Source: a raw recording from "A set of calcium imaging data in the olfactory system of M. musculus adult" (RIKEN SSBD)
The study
In vivo two-photon GCaMP imaging of olfactory sensory neurons, their axon terminals in glomeruli, and mitral/tufted cells. The collection compares activity during nasal airflow (natural breathing, artificial sniffing or continuous flow) and during odors at several dilutions.

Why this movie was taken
It is one of many odor recordings. It shows the olfactory bulb of a living, tracheotomized adult mouse, with GCaMP3 (brighter when calcium rises) in mitral/tufted cells, inferred to be dendrites in glomeruli. Acetophenone 1:100 (inferred from the label) is given for 12 s, with artificial sniffing at one cycle per 0.6 s (inferred). Onset is not recorded; about 55 s is inferred from other trials, so the end would be about 67 s. Both panels show the same 465 x 24 µm strip, 0.66 µm per pixel. Top: gray fluorescence, lightly smoothed. Bottom: dF/F against the 48-53 s mean, blurred 4 µm; black no change, red +30%, yellow +80%, white +150% or more, blue -25%, cyan -50%. There are 259 frames, 0.108 s apart, each the mean of 3 scans, covering 48.0-75.9 s of an 81 s recording. Motion and bleaching are uncorrected.

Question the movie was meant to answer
Does the calcium signal change around the odor period or with the sniff cycle, and if so where, when and in which direction?

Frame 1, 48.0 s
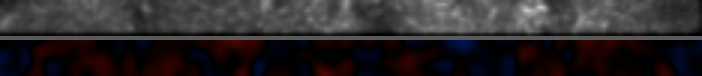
Mitral and tufted cells are the olfactory bulb's output neurons, and here they are probably resting between odors. Each typically sends one apical dendrite into a glomerulus, where its tuft receives glutamate from sensory axons that share one odorant receptor. Spikes that spread back into the tuft, together with synaptic input, raise calcium and brighten GCaMP3. Periglomerular, short-axon and granule cells inhibit these neurons, so an odor can excite some glomeruli and push others below baseline. Airflow matters too: artificial sniffs deliver odor in pulses, and in other work many sensory neurons also respond to the mechanical force of air. The experiment asks how acetophenone, expected near 55 s, adds to or disrupts that sniff-driven activity.

Finely mottled neuropil fills the strip, consistent with tangled dendritic tufts, and darker gaps break it up, perhaps glomerular borders or blood vessels. One small patch is brightest, but resting brightness also depends on sensor level and dendrite density, so it need not be more active. Calcium sits close to its 48-53 s mean: weak rises and dips are interspersed along the strip, with no glomerulus-sized domain standing out. These could be ongoing activity or photon noise, and a single frame cannot reveal a sniff rhythm.

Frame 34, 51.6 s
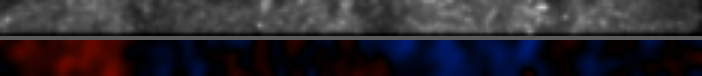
Before the expected odor, the output neurons' dendrites are not silent, and one glomerulus already follows the air. In the brighter domain of roughly 100 µm beyond the central gap, calcium rises and falls every 0.6 s, by about 8% from trough to peak. Six peaks, from 48.2 to 51.2 s, keep this pace, which matches the inferred sniff cycle, and at 51.6 s the domain sits in a trough, about 5% below its mean. Without odor, each artificial sniff probably drives it mechanically, or carries traces of room odor. In other work, most tufted cells imaged without odor lock to the sniff, but few mitral cells do (PMC7378796), so tufted dendrites may dominate here.

The end domain, about 85 µm wide, behaves differently. It rises to about +8% at 51.6 s, filling the tissue up to the dark gap that probably marks its border. Smaller rises came near 49.1 and 50.5 s, at no fixed interval, so this looks like spontaneous, shared activity of sister cells coupled within one tuft. Coherence over distances far larger than the blur makes photon noise an unlikely explanation for either domain. The tissue pattern holds steady, arguing against large movement.

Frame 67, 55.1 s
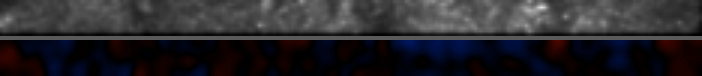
The output neurons are still in their pre-odor state at 55.1 s: no glomerulus has begun a sustained rise or fall. This does not argue against a response, since the onset near 55 s is inferred and odor needs time to reach the epithelium.

The domain beyond the central gap keeps pulsing with the expected sniff cycle. Its calcium peaks at 51.8, 52.3, 53.0, 53.6, 54.2 and 54.8 s, usually 3-7% above its mean, and falls as low as -7% between. At 55.1 s it is simply near a trough, so its low values are one phase of airflow-driven activity, not inhibition.

The end domain shows no such rhythm. It lost its rise by 52.0 s, lay about 4% below its mean around 53.5 s and was briefly up by 3% at 53.9 s. A fall within about half a second fits a short bout of tuft activity followed by calcium clearance and GCaMP3 decay. A neighboring stretch rose faintly near 54.5 s, by about 3%, which is within its ongoing flicker.

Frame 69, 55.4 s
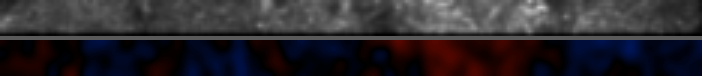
The output neurons of the brighter glomerular domain beyond the central gap rise together on what appears to be an ordinary sniff. Their dendrites go from about 2% below the 48-53 s mean at 55.1 s to about 5% above it by 55.4 s, across most of roughly 100 µm. The peak arrives 0.55 s after the last one, at 54.8 s, and is no larger than those before it, so this is the next beat of the pre-odor rhythm rather than a new event. A nearly synchronous start fits a shared volley of sensory input, perhaps amplified by coupling within the tuft. The tissue texture stays in place, so movement is an unlikely cause.

Although the timing is close to the inferred odor onset, nothing here requires acetophenone: airflow alone has produced the same rise on every cycle since 48 s. The other glomeruli remain near baseline. The domain beyond it dips by 3-5%; lateral inhibition could do this, but the change barely exceeds ongoing flicker.

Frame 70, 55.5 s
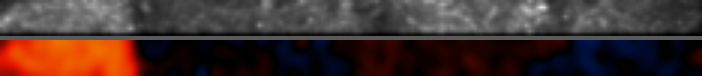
The output neurons sharing the end glomerulus fire into a strong, collective response: dendritic calcium climbs from near its 48-53 s mean to roughly 45% above it in about 0.1 s, far beyond the domain's earlier flickers of at most 8%. The rise fills the whole domain, about 85 µm, and stops sharply at the dark gap, which supports reading that gap as a glomerular border. Raw fluorescence also brightens there, while neighboring tissue keeps its pattern, so movement is an unlikely cause.

Such an abrupt, uniform start probably reflects a synchronous volley from sensory axons sharing one receptor, driving bursts that coupling within the tuft helps recruit. The timing fits acetophenone arriving on a sniff, although one peak cannot rule out a large spontaneous burst.

The domain beyond the central gap eases from about +5% to +3%, as expected just after its usual airflow peak; it shows no odor response yet. Tissue just across the border stays near its mean, showing neither spread nor clear lateral inhibition.

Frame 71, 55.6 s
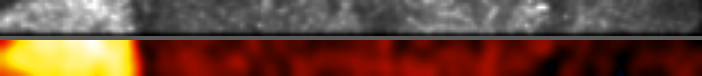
The output neurons of the end glomerulus are still being driven hard: tuft calcium roughly doubles its 48-53 s mean, up from about 45% one frame earlier, and the half nearer the border climbs highest. Two successive large steps suggest that spikes and synaptic input are still adding calcium faster than it is cleared, although GCaMP3's slow rise also delays the visible peak. The response still stops at the dark gap.

Dendrites across most of the remaining strip now rise together, weakly, by about 10-17%, including tissue just across the border that was near its mean. Acetophenone at 1:100 may weakly drive many receptor types, or the same sniff may deliver a shared mechanical input. Scattered light from the end glomerulus is unlikely to reach so far, but a small focus shift could contribute to so uniform a rise. The domain beyond the central gap joins in, reaching about +14% when its airflow rhythm should be sinking toward a trough. This break in its usual timing favors odor over ordinary airflow. No lateral inhibition is evident.

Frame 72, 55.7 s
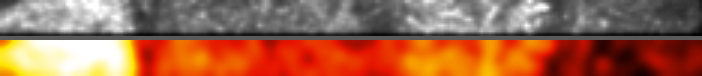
Acetophenone probably now recruits output neurons across several glomeruli, at different strengths. In the end glomerulus, tuft calcium goes from about double to roughly 135% above its mean, reaching the display's limit of 150% in about a third of the domain. Dendrites in the wide middle stretch climb from about 10-15% to 30-45%, and those beyond the central gap reach roughly 50%.

This weakens my focus-shift explanation: the rise now differs by domain, the neuropil keeps its texture as it brightens, and tissue past the brighter domain stays near +15%, with patches near its mean. That abrupt step probably marks another glomerular border.

The weaker domains climb steeply one or two frames after the end glomerulus. In other work, less sensitive receptor inputs respond later within a sniff, which could explain the lag, though smaller signals also take longer to emerge from noise. Shared mechanical drive may contribute, but the pre-odor airflow pulses beyond the gap never exceeded about 7%. The weak far domain could lack strong input or be held back by inhibition.

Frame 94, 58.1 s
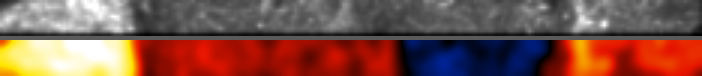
The glomeruli now part ways: acetophenone, presumably still flowing, drives output neurons in some on every sniff and only briefly excites others. The end glomerulus pulses about every 0.6 s, peaking at 140-150% near 56.2, 56.9 and 57.4 s and +132% at 58.1 s, and falling only to +90-115% between, so each sniff renews its drive before calcium clears.

Beyond the central gap, dendritic calcium reaches about +90% at 55.9 s, then +60% and +23% on the next two sniffs, and passes below its mean near 57.8 s, to about -7% at 58.1 s. Its bright processes dim in place while both neighbors stay elevated, arguing against movement or bleaching. Excitation thus fails over about three sniffs, and the undershoot suggests that baseline firing is also suppressed. In other work, odor opens a short window of excitability that prolonged inhibition then closes (PMC12236928, a preprint); reduced sensory input could contribute.

The middle stretch peaks near +65-85%, about 0.2-0.3 s after the end glomerulus, and declines to +20-30%. The far domain is recruited stepwise, about +17%, +33% and +42% on successive sniffs, so slow build-up or release from early inhibition may set its gain.

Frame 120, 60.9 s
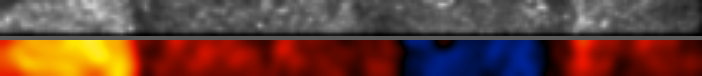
Acetophenone still drives the output neurons, and calcium in the active glomeruli both pulses and slowly declines. The end glomerulus peaks about every 0.6 s, from +132% at 58.1 s to +101% at 61.1 s, with troughs sinking from about +80% to +68%; at 60.9 s it has just left a trough. The far domain follows in step, or perhaps 0.04 s later. A pace equal to the inferred sniff cycle makes bursts of firing on each sniff likely. Receptor adaptation, weaker transmitter release or growing inhibition could explain the decline.

The middle stretch pulses almost exactly in antiphase, by only a few percent: nearest the end glomerulus it is about +28% in the 59.0 s trough and +14% at the 60.4 s peak. That argues against one shared focus shift and suggests a different preferred sniff phase. In other work, tufted and mitral cells also lock to different parts of the sniff (PMC7378796); delayed sensory input or inhibition could set it here.

The domain beyond the central gap stays about 5-10% below its mean, and its rhythm shrinks to roughly half its pre-odor size. This supports sustained suppression rather than a trough between peaks.

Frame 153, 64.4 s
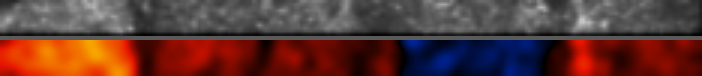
Acetophenone still drives the output neurons on every sniff, and each glomerulus keeps its direction of response, which suggests that the circuit has settled into a sustained pattern. In the end glomerulus, peaks ease from about +100% to +90% and troughs from about +57% to +49% at 64.4 s, where a trough coincides with this view. The decline is therefore real but slow, and much smaller than the swing within one sniff. Other work traces habituation over tens of seconds mainly to adapting sensory neurons (PMC4585128); weaker transmitter release or growing inhibition could also contribute here.

The middle stretch stays at about +10-20%, lowest as the end glomerulus peaks and highest as it falls, so their opposite sniff phases persist. The far domain remains in step with the end glomerulus, pulsing between about +10% and +25%, strongest along a bright process near its border that swings between about +20% and +45%.

Beyond the central gap, calcium remains about 5-10% below its mean, with only a faint ripple. Persistence across several sniffs favors tonic suppression, although reduced sensory input remains possible.

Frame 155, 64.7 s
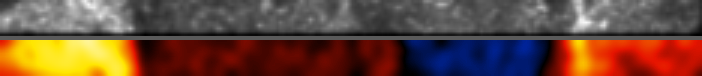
Output neurons in the end glomerulus fire a fresh burst, probably on one sniff of acetophenone. Tuft calcium climbs from about +50% to +75% in one frame, then more slowly to about +85%, within roughly a third of a sniff cycle. The slowing suggests that the input volley is passing its peak.

The far domain rises with it, from about +13% to +29%. Its bright process, probably a thick dendrite or tuft branch, more than doubles, from about +25% to +60%. This domain climbs more evenly, hinting at a slightly later drive.

Meanwhile, dendrites in the middle stretch nearest the end glomerulus ease from about +16% to +11%. Opposite changes within one cycle strengthen the case for different sniff phases and argue against a shared focus shift. Beyond the central gap, calcium stays 7-9% below its mean, with no visible sniff-linked excitation in these frames.

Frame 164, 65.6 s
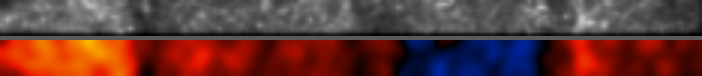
The output neurons keep pulsing at the pace expected of artificial sniffing. In the end glomerulus, calcium falls from about +85% at 64.7 s to +47% near 65.0 s, returns to +84% by 65.3 s and is back near +46% by 65.6 s. Each sniff probably drives a volley of sensory input, and calcium clears only partly before the next, leaving a raised floor.

The far domain peaks and dips with it, its bright process swinging between about +60% and +30%. Dendrites at the central gap itself share this phase, weakly. The middle stretch nearest the end glomerulus does the reverse, near +11% at those peaks and +17-20% between them. Slower sensory input, or inhibition early in the sniff followed by release, could set this delay of about half a cycle. Tissue between two in-phase regions pulses the other way, so neither movement nor a change of focus easily explains it.

Beyond the central gap, calcium stays about 5-10% below its mean. Only a ripple of about 4% remains, near the middle stretch's phase, supporting tonic suppression with little sniff-linked drive left.

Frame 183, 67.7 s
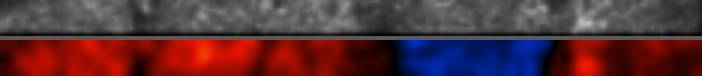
Sensory drive to the end glomerulus has probably just stopped, as acetophenone's inferred end near 67 s would predict. Its output neurons were still pulsing: tuft calcium peaks near +82%, +89% and +84% at 65.8, 66.5 and 67.0 s, with troughs at +46-48%. It then falls past that floor at 67.4 s and keeps falling, to about +20% by 67.7 s, when a 0.6 s rhythm predicts another peak. A missing volley lets calcium drain through the usual floor, so that floor was probably refreshed by each sniff. The far domain also misses its peak, staying near +10%, and its bright process drops to about +20-25%.

The middle stretch now splits. Next to the end glomerulus, dendrites climb from about +13% at 67.0 s to +24%, while those at the central gap fall from about +14% to +4%. The climb could be a delayed response to the last odor sniff, or release from inhibition by the end glomerulus's circuit. Beyond the gap, suppression does not lift but deepens slightly, from about -8% to -12%, so it outlasts the excitation, at least briefly.

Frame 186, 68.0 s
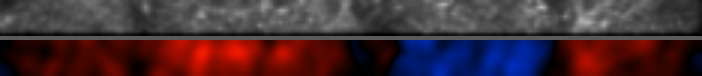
The output neurons of the end glomerulus receive no visible new volley, and their tufts clear most of the remaining calcium. Their signal drops from about +20% to +14% in one frame, then to roughly +7% by 68.0 s, with patches at the mean. The smooth, slowing fall since the last peak, with a time constant of roughly 0.4 s, fits calcium extrusion and buffering, plus GCaMP3's own decay. It supports the end of odor drive: extra calcium persisted because sniffs renewed it, not because the cells kept firing on their own.

The far domain's bright process also fades, but mostly after 67.9 s.

Dendrites in the middle stretch nearest the end glomerulus hold near +20-25%, easing slightly, while tissue toward the central gap is almost back at its mean. Lasting this long past the end glomerulus's last peak suggests slower receptor input or release from inhibition; a single late sniff response is still possible. Beyond the central gap, calcium remains about 12% below its mean. Suppression there probably relies on slow inhibition or reduced sensory input, rather than on ongoing activity in the end glomerulus.

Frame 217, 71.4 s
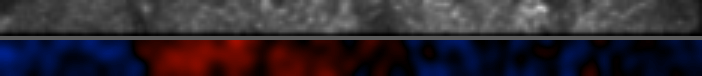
The bulb is recovering from acetophenone at a different pace in each glomerulus. Calcium in the end glomerulus passes below its mean near 68.4 s, then stays about 4-7% under it, so its output neurons are probably less active than before the odor. Receptor adaptation, lingering inhibition or cellular after-hyperpolarization could explain this. Bleaching alone fits poorly, because the domain beyond the central gap climbs meanwhile from about -12% to near its mean.

That climb brings its sniff rhythm back. From about 69.7 s its calcium again peaks every 0.6 s, first at -1% and reaching +1% at 71.0 s, with troughs between; at 71.4 s it is rising from one, near -3%. Airflow thus excites these cells again as suppression lifts over a few seconds, as expected of slow inhibition fading or sensory input returning.

Dendrites in the middle stretch nearest the end glomerulus hold near +15-24% until 71.1 s, about 4 s after the inferred odor end, ruling out the single late sniff response I left open. Odor lingering on sensitive receptors, or release from inhibition, could sustain them. They drop to about +12% at 71.4 s. The far domain drifts back to its mean by about 69.1 s.

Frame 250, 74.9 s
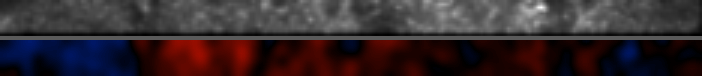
Recovery from acetophenone remains uneven, and the output neurons beyond the central gap are again firing with each expected sniff while their level climbs past baseline. Their dendritic calcium peaks at 71.6, 72.2, 72.8, 73.4, 73.9 and 74.5 s, rising from about +5% to +10-13%, while the troughs lift from about -3% to +3%; at 74.9 s it is in a trough. The pulses are at least as large as before odor and keep the same timing relative to the sniff clock. Airflow-driven input has therefore returned, and the raised floor suggests some rebound, or input stronger than before. Slow focus drift could contribute to so small a shift in level, but not to the rhythm.

The end glomerulus stays about 6% below its mean, without pulses, so its after-effect lasts well beyond the odor; its neighbors' rise makes uniform bleaching unlikely.

The middle stretch beside the end glomerulus stays near +10-15%, with a brief rise to +21% at 72.9 s, and is weaker toward the central gap. It may contain differently tuned glomeruli, one still receiving lingering odor or released from inhibition. The far domain stays near baseline.

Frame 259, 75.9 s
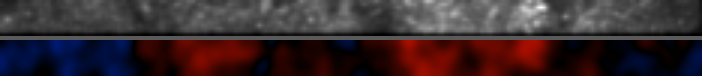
The output neurons beyond the central gap are no longer suppressed, and their sniff-paced pulses continue. Their dendritic calcium rises from about +3% at 74.9 s to +13% by 75.1 s, falls to roughly +6%, then reaches about +17% at 75.8 s and is near +12% at 75.9 s. These two peaks continue a train running since about 69.7 s at the pace seen before odor, which favors one burst per sniff. With acetophenone presumably gone, airflow-driven input is probably reaching cells released from inhibition, and its floor is now above the pre-odor mean. The rise fills the domain and stops at its borders while the neuropil keeps its texture, making the focus drift I raised at 74.9 s an unlikely main cause.

Beside the end glomerulus, the middle stretch eases from about +12% to +5%, then recovers to +9% by 75.9 s, so a weak after-response persists. The end glomerulus stays about 6% below its mean without a clear pulse, and the far domain hovers near or slightly below baseline. About 9 s after the inferred odor end, the glomeruli that acetophenone excited and suppressed most lastingly still differ, now with opposite signs.

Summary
Each glomerulus gathers sensory axons sharing one odorant receptor onto the dendritic tufts of mitral and tufted cells, while local interneurons shape their firing. From 48 to 55.4 s, tuft calcium beyond the central gap already pulsed every 0.6 s, by about 8%; the end domain flickered irregularly. At 55.5 s the end glomerulus began a strong response, reaching about 135% above its mean by 55.7 s and nearly 150% by 56.2 s, as the middle stretch and the domain beyond the gap also rose. The far domain built up over the first three sniffs. Beyond the gap, excitation peaked near +90%, shrank over three sniffs and turned into suppression, about 5-10% below its mean by 58.1 s. The end and far domains pulsed on every cycle until 67.0 s, while the end domain's peaks declined from nearly 150% to about 85%. The end glomerulus missed its next expected peak at 67.7 s, probably as odor stopped, then drained below its mean. The middle stretch stayed elevated beside the end glomerulus. Beyond the gap, suppression lifted and the 0.6 s pulses returned from about 69.7 s, peaking at about +17% by 75.8 s.

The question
The movie answers the odor part clearly: calcium changes at the expected onset and end, with direction set by glomerulus. The 55.5 s frame shows abrupt excitation of the end glomerulus; 60.9 s shows excitation beside sustained suppression; 67.7 s shows drive failing; 75.9 s shows reversed after-effects. Three further recordings of this odor and field repeat the pattern.

It also largely answers the sniff part. Before odor, the domain beyond the gap alone clearly follows the inferred 0.6 s cycle. During odor, the end and far domains follow it strongly and the middle stretch follows it weakly, half a cycle apart, while the airflow rhythm beyond the gap shrinks to about half. After odor that rhythm returns with its old timing. Without a sniff or valve record, absolute phase and latency stay unknown, and uncorrected motion and bleaching limit confidence in small, slow changes.

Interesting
First, the domain beyond the central gap follows airflow without odor, is excited to about +90%, then suppressed, then pulses again from a slightly raised floor. This could mean fast sensory input overtaken by slow inhibition, followed by returning airflow drive with some rebound. The sequence is clear, its cause uncertain. Imaging sensory terminals in the same glomerulus, or blocking GABA receptors locally, would separate lost input from inhibition.

Second, the middle stretch pulses opposite to the end glomerulus and outlasts it by seconds. Slower receptors or release from inhibition could explain both. I am confident of the phase difference, which recurs in all four recordings, but not of its cause. Recording airflow, varying sniff rate and comparing continuous flow would test it; silencing the end glomerulus's input would test release.

Third, the end glomerulus stays about 6% below its mean until at least 75.9 s. Receptor adaptation or after-hyperpolarization could cause this. A similar dip follows odor in the other recordings, while resting brightness there starts at similar levels, so lasting bleaching is an unlikely main cause. No-odor controls, longer recordings and a second odor pulse given during the dip would help.

